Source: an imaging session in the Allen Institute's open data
# In primary visual cortex, a small eye movement changes which cells answer a picture

A head-fixed mouse watched the same eight photographs for an hour. The pictures held still on the screen, but the mouse's eye did not. About six times a minute, more often during running than at rest, it jumped sideways by roughly six degrees, and a partly different set of neurons took over the response. Some cells that fired vigorously to a photograph fell almost silent, and others began to answer it. Eye position predicted a cell's next response better than running, pupil size or repetition did. While the mouse sat still, an old picture seen just after an eye movement drove the cortex harder than a switch to a different picture.

This mouse also alternated between long rests and bursts of fast running, which exposed different working modes of the same tissue. At rest, flashes often left the circuit ringing at about 3.5 cycles per second. Running stopped the ringing and enlarged the responses. For several seconds after a run, the cells answered at only half to two-thirds of their resting strength.

## The circuit and the experiment

The cells are excitatory neurons 175 micrometres deep in primary visual cortex, in layer 2/3. Such neurons receive visual signals largely by way of layer 4, combine them with local excitation, inhibition and feedback, and send the result to higher visual areas. Each responds to a limited patch of the retina, its receptive field.

The mouse, a five-month-old male, had been trained to lick for water when a picture changed. On this day the spout was withdrawn and it simply watched. The photographs were not its training set, although it had met them in six earlier sessions. Each flash lasted a quarter of a second and was followed by half a second of grey. A picture typically repeated about twelve times before another replaced it. There were 362 changes and 168 omitted flashes. Five minutes of grey screen came before and after, and a short film ended the session. The mouse ran during 3% of flashes in the first twenty minutes and 37% thereafter.

The slow calcium indicator GCaMP6s reported the activity of 446 cells. "Activity" below means the summed size of detected calcium events, which favours bursts and misses many single spikes. It also includes some light from the neuropil, the surrounding mesh of axons and dendrites. Where fluorescence is named, it is the cell's own signal after subtracting the neuropil. Eye angles are estimated from the size of the eye and are approximate. Ranges in parentheses are 95% confidence intervals.

The basic response was sparse and selective, as expected in this layer. It began about 80 milliseconds after a flash appeared. Of the 446 cells, 290 distinguished among the pictures, yet the median flash drew events from only four, and 22 cells supplied half of all activity during flashes. The population's fluorescence nevertheless identified the picture on 91% of held-out flashes, against a chance level of 12.5%.

## A few degrees of gaze change the responding cells

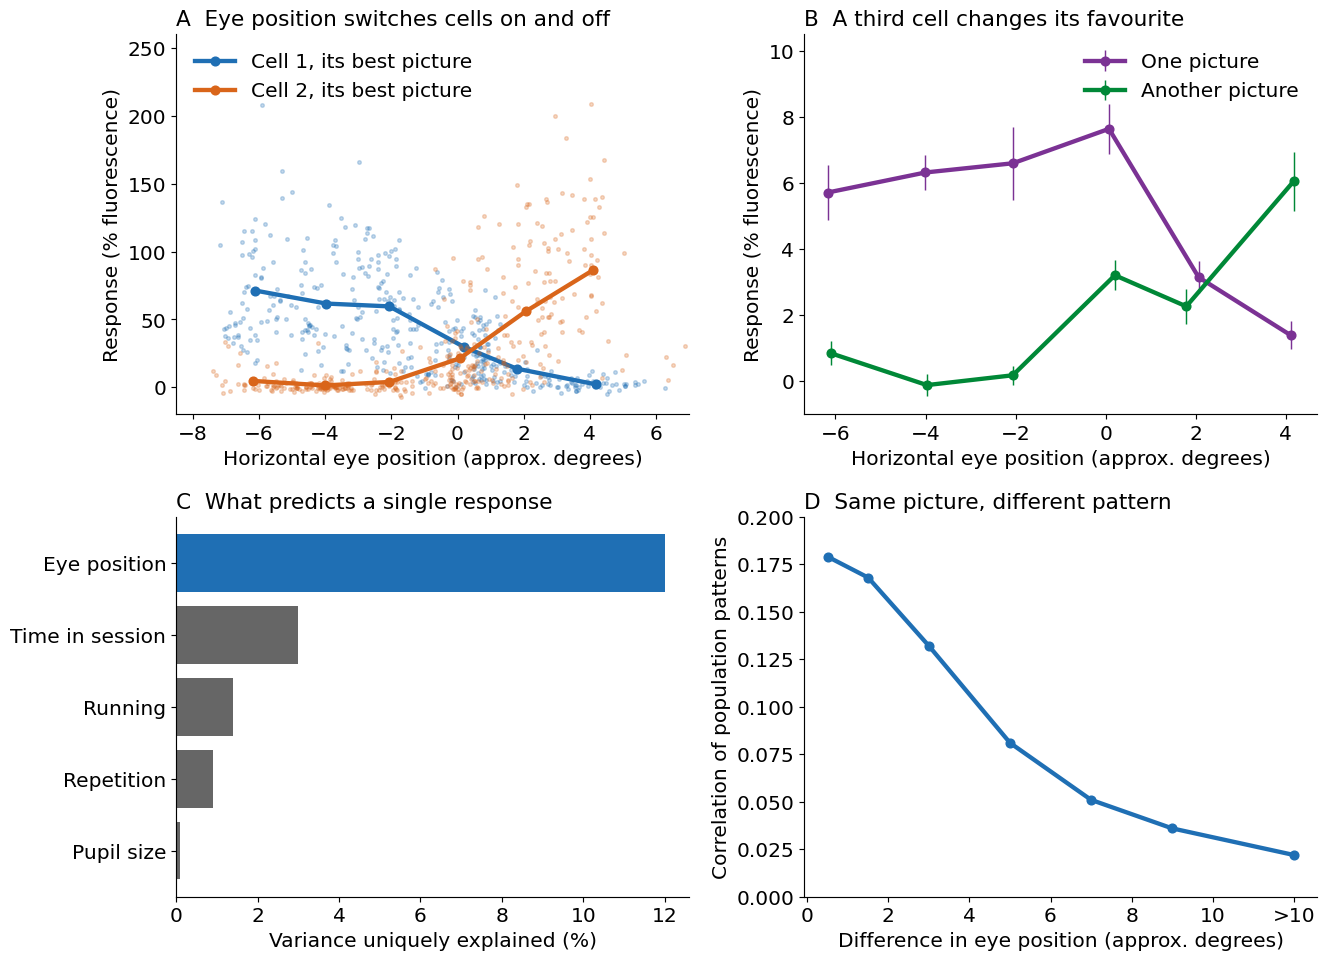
The eye ranged over about 11 degrees horizontally, enough to take some cells from full response to near silence (panel A shows two strong examples, each dot one flash in the still mouse). Among 163 selective cells that fired often enough to study, 99 depended significantly on eye position in their events, and 131 did so in their fluorescence.

Eye position alone accounted for 12% of the flash-to-flash variance in a cell's fluorescence response to its best picture, averaged over these cells and tested on held-out flashes (panel C). In the most sensitive cells it accounted for more than half. Time in the session uniquely explained 3%, running 1.4% and pupil size almost nothing. Running and pupil overlap, but even taken together, with no competitor, they explained only 8%. The eye's share was essentially unchanged when brain movement was allowed for, or when only still periods were counted. Most of the variance remained unexplained.

The population pattern evoked by one picture lost half its similarity when the eye moved by about five degrees (panel D). A readout trained at one eye position named the picture on 79 to 88% of flashes at that position, but on only 46 to 51% at a position eight degrees away. A cell's favourite picture agreed between independent sets of flashes 59% of the time at the same eye position, and 28% of the time across positions. Panel B shows one cell changing its favourite.

Two mechanisms could do this. A signal about the eye's position could turn each cell's gain up or down, in which case the cell should favour the same gaze for every picture. Or the eye could simply slide a different part of the photograph into the receptive field, in which case the best gaze should depend on the picture. The cells support the second account. Across 93 cells that answered two pictures, the effect of gaze was highly repeatable for the same picture (correlation 0.83) and unrelated between pictures (near zero).

The handover was also abrupt. Across 34 saccades, the rapid jumps of the eye, gaze preferences measured at other times predicted the pattern of rising and falling cells better than zero in 32. Slow drift of the tissue cannot produce that. Although their receptive fields were not mapped, these neurons evidently report what lies on their patch of retina, and much of their picture preference does not survive a modest shift.

## At rest, a saccade boosts the next response more than a picture change

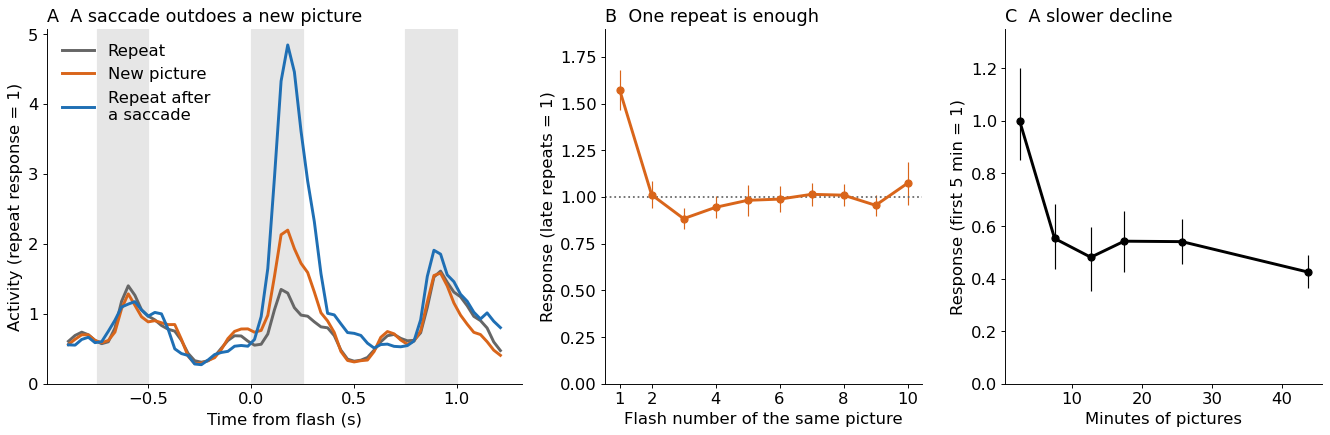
In the still mouse, 53 saccades fell in the grey gap between two flashes of the same picture. The following flash evoked 3.0 times the usual activity (2.1 to 3.9), whereas a real change of picture evoked 1.5 times (1.3 to 1.8). The extra activity arrived with the flash, shaded in panel A, and was mostly gone by the next one. Comparing flashes with the same picture and similar eye position, pupil size and time in the session left the boost at 2.9-fold. In fluorescence the contrast was milder, 1.9-fold against 1.45-fold.

One likely contributor is that a saccade moves the picture onto inputs that have not just been used. That cannot easily be the whole story, because a different picture should also recruit fresh inputs. Timing mattered too. Saccades within about a quarter of a second of the flash boosted it roughly fourfold, and earlier ones about twofold. The 26 saccades made on the long grey screen did not clearly raise the cells' activity (1.15 times baseline, 0.84 to 1.57). Yet saccades on grey brightened the neuropil by about 1%, as much as an ordinary flash did.

A saccade may thus deliver an input of its own that fires few cells until a picture arrives. Other work shows that mouse visual cortex receives a non-visual saccade signal from the pulvinar, a thalamic nucleus (Miura and Scanziani, Nature, 2022). That pathway is a candidate, although a jolt of arousal could act similarly. About a third of the saccades between flashes came with a twitch of the running disc, but twitches alone raised the response only 1.3-fold. The advantage was also specific to stillness. During running, saccades and picture changes each raised the response about 1.8-fold.

## Adaptation takes one flash, and then several minutes

With no reward at stake, the cells still marked a change of picture. Over the whole hour, the first flash of a different picture evoked 1.57 times the activity of late repeats, and recruited on average twelve cells instead of six. The second flash was already down to 1.01 (panel B above). The proportional boost was similar at rest and during running, at 1.5 to 1.7. A single omitted flash restored part of the response, to 1.35 times the repeat level.

A loss that develops in one flash and partly recovers in an extra three-quarters of a second fits short-term depression of recently used synapses. Models built on such depression reproduce neural and behavioural features of this task (Hu and colleagues, PLoS Computational Biology, 2021). Calcium imaging cannot separate it from inhibition or adaptation earlier in the pathway.

A slower loss ran alongside (panel C above). In the still mouse, responses in the first five minutes were twice those at ten to twenty minutes, and they changed much less afterwards. Matching eye position and pupil reduced the ratio to 1.6, or 1.4 in fluorescence. A fading indicator is an unlikely cause, since resting brightness fell only 3% over the hour and grey-screen activity was the same afterwards to within about 2%. The responses thus habituated within the session to pictures already met in six earlier ones. Whether they habituated to these particular photographs or to flashing in general is unknown.

## Running lifts responses, and stopping depresses them

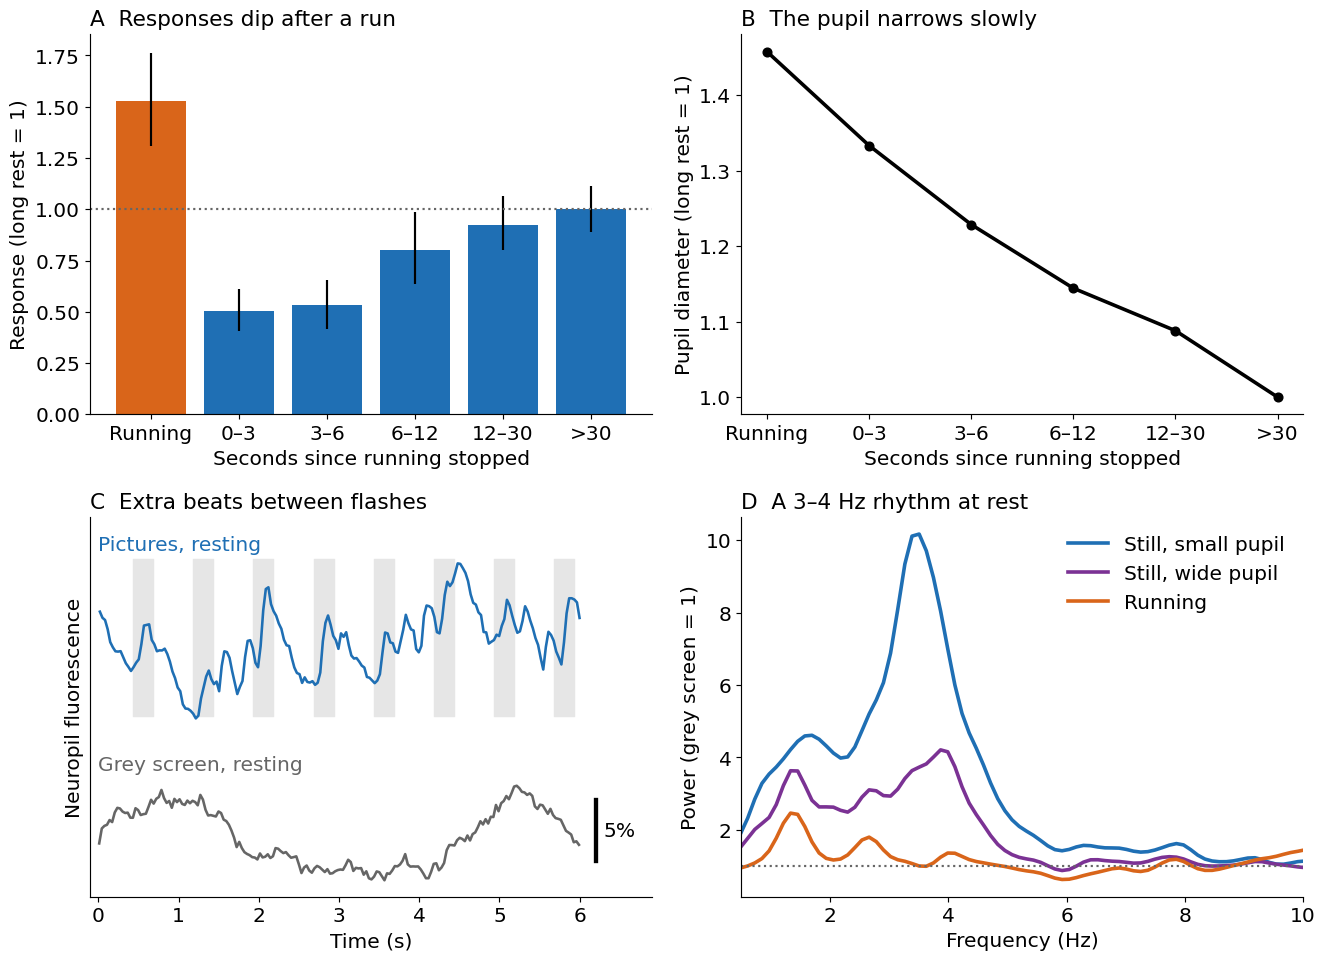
Once the strong responses of the opening minutes had passed, running raised flash responses to 1.5 times their level during long rest (1.3 to 1.8). When the mouse stopped, they fell straight past the resting level to about half of it. They stayed there for six seconds and recovered over the next ten to thirty (panel A). The pupil meanwhile narrowed slowly, and was still 23 to 33% wider than at rest during the dip (panel B). A wide pupil therefore accompanied both the strongest and the weakest responses, which helps explain why pupil size predicted so little.

The dip appeared in cell fluorescence and in the neuropil as well as in events. Averaged over the first ten seconds, the response was 0.61 of the resting level, or 0.73 after matching picture, eye position and time. Gaze and habituation thus explain only part of it.

Gaze did explain much of another apparent effect. Running shifted the eye by nearly two degrees and kept it away from one end of its range. Without allowing for this, running seemed to enhance 58 of the 163 well-driven cells and suppress 36. With eye position included, it enhanced about 60 and suppressed only 13. Many seemingly suppressed cells had probably just lost their view of the feature that drove them.

Enhancement by running is well known. It has been attributed to interneurons that inhibit other interneurons (Fu and colleagues, 2014), although several inhibitory classes become more active during running with visual stimulation (Pakan and colleagues, eLife, 2016). The cause of the dip is a guess: the drive that accompanies movement may end at once, while inhibition or adaptation built up during the run takes seconds to clear.

## The resting circuit rings at 3.5 hertz

During quiet rest, the neuropil produced a clear extra beat after about one flash in five (panel C above). The beats varied from flash to flash, so they remained after the average flash response was removed. They formed a broad peak at 3.5 hertz (panel D).

The rhythm needed both a stimulus and a quiet animal. With the mouse still and its pupil small, power at about 3 to 4 hertz was 8.5 times that on a grey screen at rest. Against the same reference it was about 4 with a wide pupil and 1.2 during running. The rhythm was weak during the dip after a run and returned at nearly full strength in later long rests, so it followed the animal's state. It was also short-lived. When a flash was omitted, power fell by three-quarters within a second of the last picture's disappearance.

Sideways brain movement was unrelated to it. When the rhythm was strong, cell events were four to five times as frequent at one phase as at the opposite phase, though leakage of neuropil light could exaggerate that figure.

Electrical recordings have found visually evoked 3 to 5 hertz oscillations in mouse visual cortex (Einstein and colleagues, 2017) and tied this band to the loop between thalamus and cortex (Nestvogel and McCormick, 2022). The beats here are probably the calcium trace of that rhythm, a damped resonance that a flash can set off and running suppresses. The thalamus was not recorded, and variable responses to the start and end of a quarter-second flash could add power at a similar frequency.

## After habituation, pictures redistribute activity more than they add to it

The grey screen did not silence the layer. In the still mouse, total activity during the picture stream, gaps included, averaged only 9% higher than on grey. It was about 80% higher in the first five minutes, and level with grey over the remainder taken together. What stayed different was its timing and which cells supplied it.

On grey, the median cell produced about one event every two minutes while a few cells were much busier. The 45 busiest in one grey period were, as a group, only 59% as active during pictures as in the other grey period. The remaining cells gained about 50%. Only about half of the 45 individually declined, and which cells were busiest itself changed considerably between the two grey periods. A plausible mechanism is that each flash recruits widespread inhibition, which holds down spontaneously active cells unless the picture happens to excite them.

Spontaneous and evoked activity were not wholly separate. Cells busier on grey tended to be busier during flashes (rank correlation 0.42), which could reflect excitability or simply how easily their events were detected. But there was little sign of picture-specific groups firing together in the absence of pictures. On grey, the correlation between cells sharing a favourite picture exceeded that of other pairs by 0.005 or less, both before and after the stream.

## An omitted flash lets the grey-screen cells return

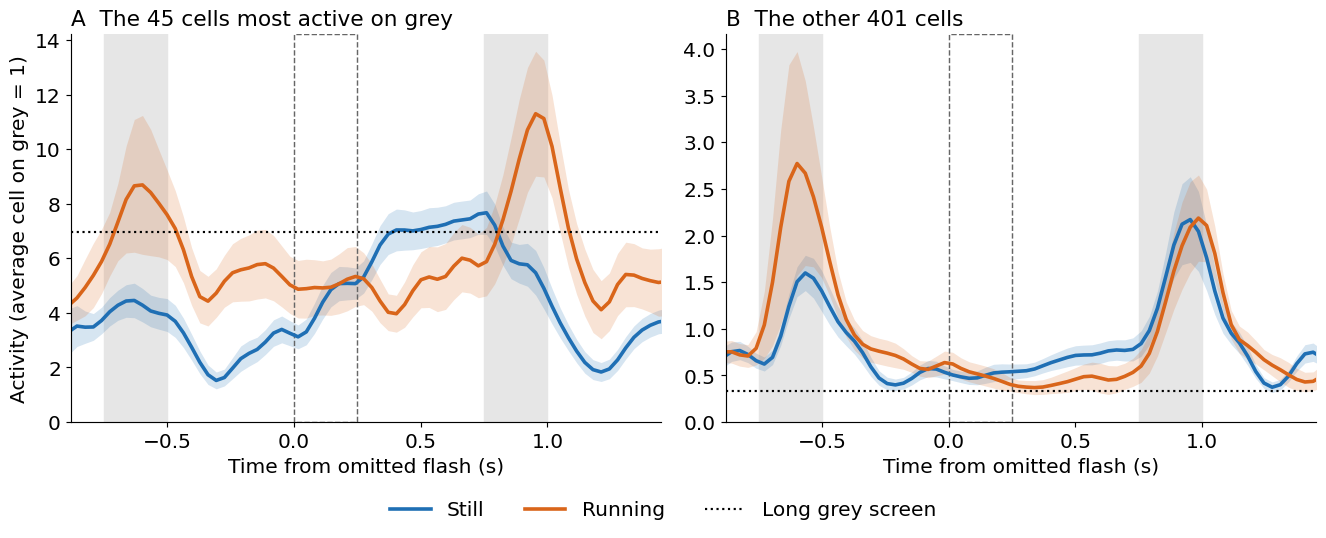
When a flash failed to appear (dashed outline), activity in the still mouse climbed to twice its level in an ordinary gap (1.5 to 2.6, over 114 omissions), or about 1.4 times in fluorescence. That could be read as a signal of violated expectation, but the identity of the cells suggests something simpler.

The 45 cells most active on the long grey screens, chosen without reference to omissions, tripled their activity and supplied 72% of the rise. Their climb began about a quarter of a second before the missing flash was due, as it did in any gap. It levelled off near their usual grey-screen rate, and the next picture pushed it down again (panel A). The rise persisted when omissions near saccades were excluded. During running, when these cells were already twice as active between flashes, the population showed no rise (0.84 times the ordinary gap, 0.6 to 1.2, over 48 omissions).

The most economical reading is that at rest each flash suppresses these cells for about a second, and an omission gives them time to recover. Electrical recordings in the same task likewise found that visual cortical firing ramps smoothly through the time of the missing image (Nitzan and Buzsáki, Science Advances, 2025). Events in the other cells also crept up (panel B), and the whole population overshot its grey-screen level by about 40%, but much of this may be neuropil light. In fluorescence the 45 cells still doubled their signal, the others did not rise, and the overshoot shrank to an uncertain 10 to 20%. Recovery could therefore account for most of the response, although a small rebound or expectation signal cannot be excluded.

## What one session can support

These results come from one patch of cortex in one mouse, and every mechanism proposed is an inference from timing and correlation. Eye movements and running were the animal's own choices. The dependence on gaze is the firmest result, while the saccade boost rests on a few dozen events and its size depends on how activity is measured.

Within those limits, two things shape the layer's answer to a photograph. The position of the picture on the retina helps select which cells can respond. The last few seconds adjust how strongly they do: whether the picture has just been shown, whether the eye has just moved, and whether the animal is running, resting or has only just stopped.

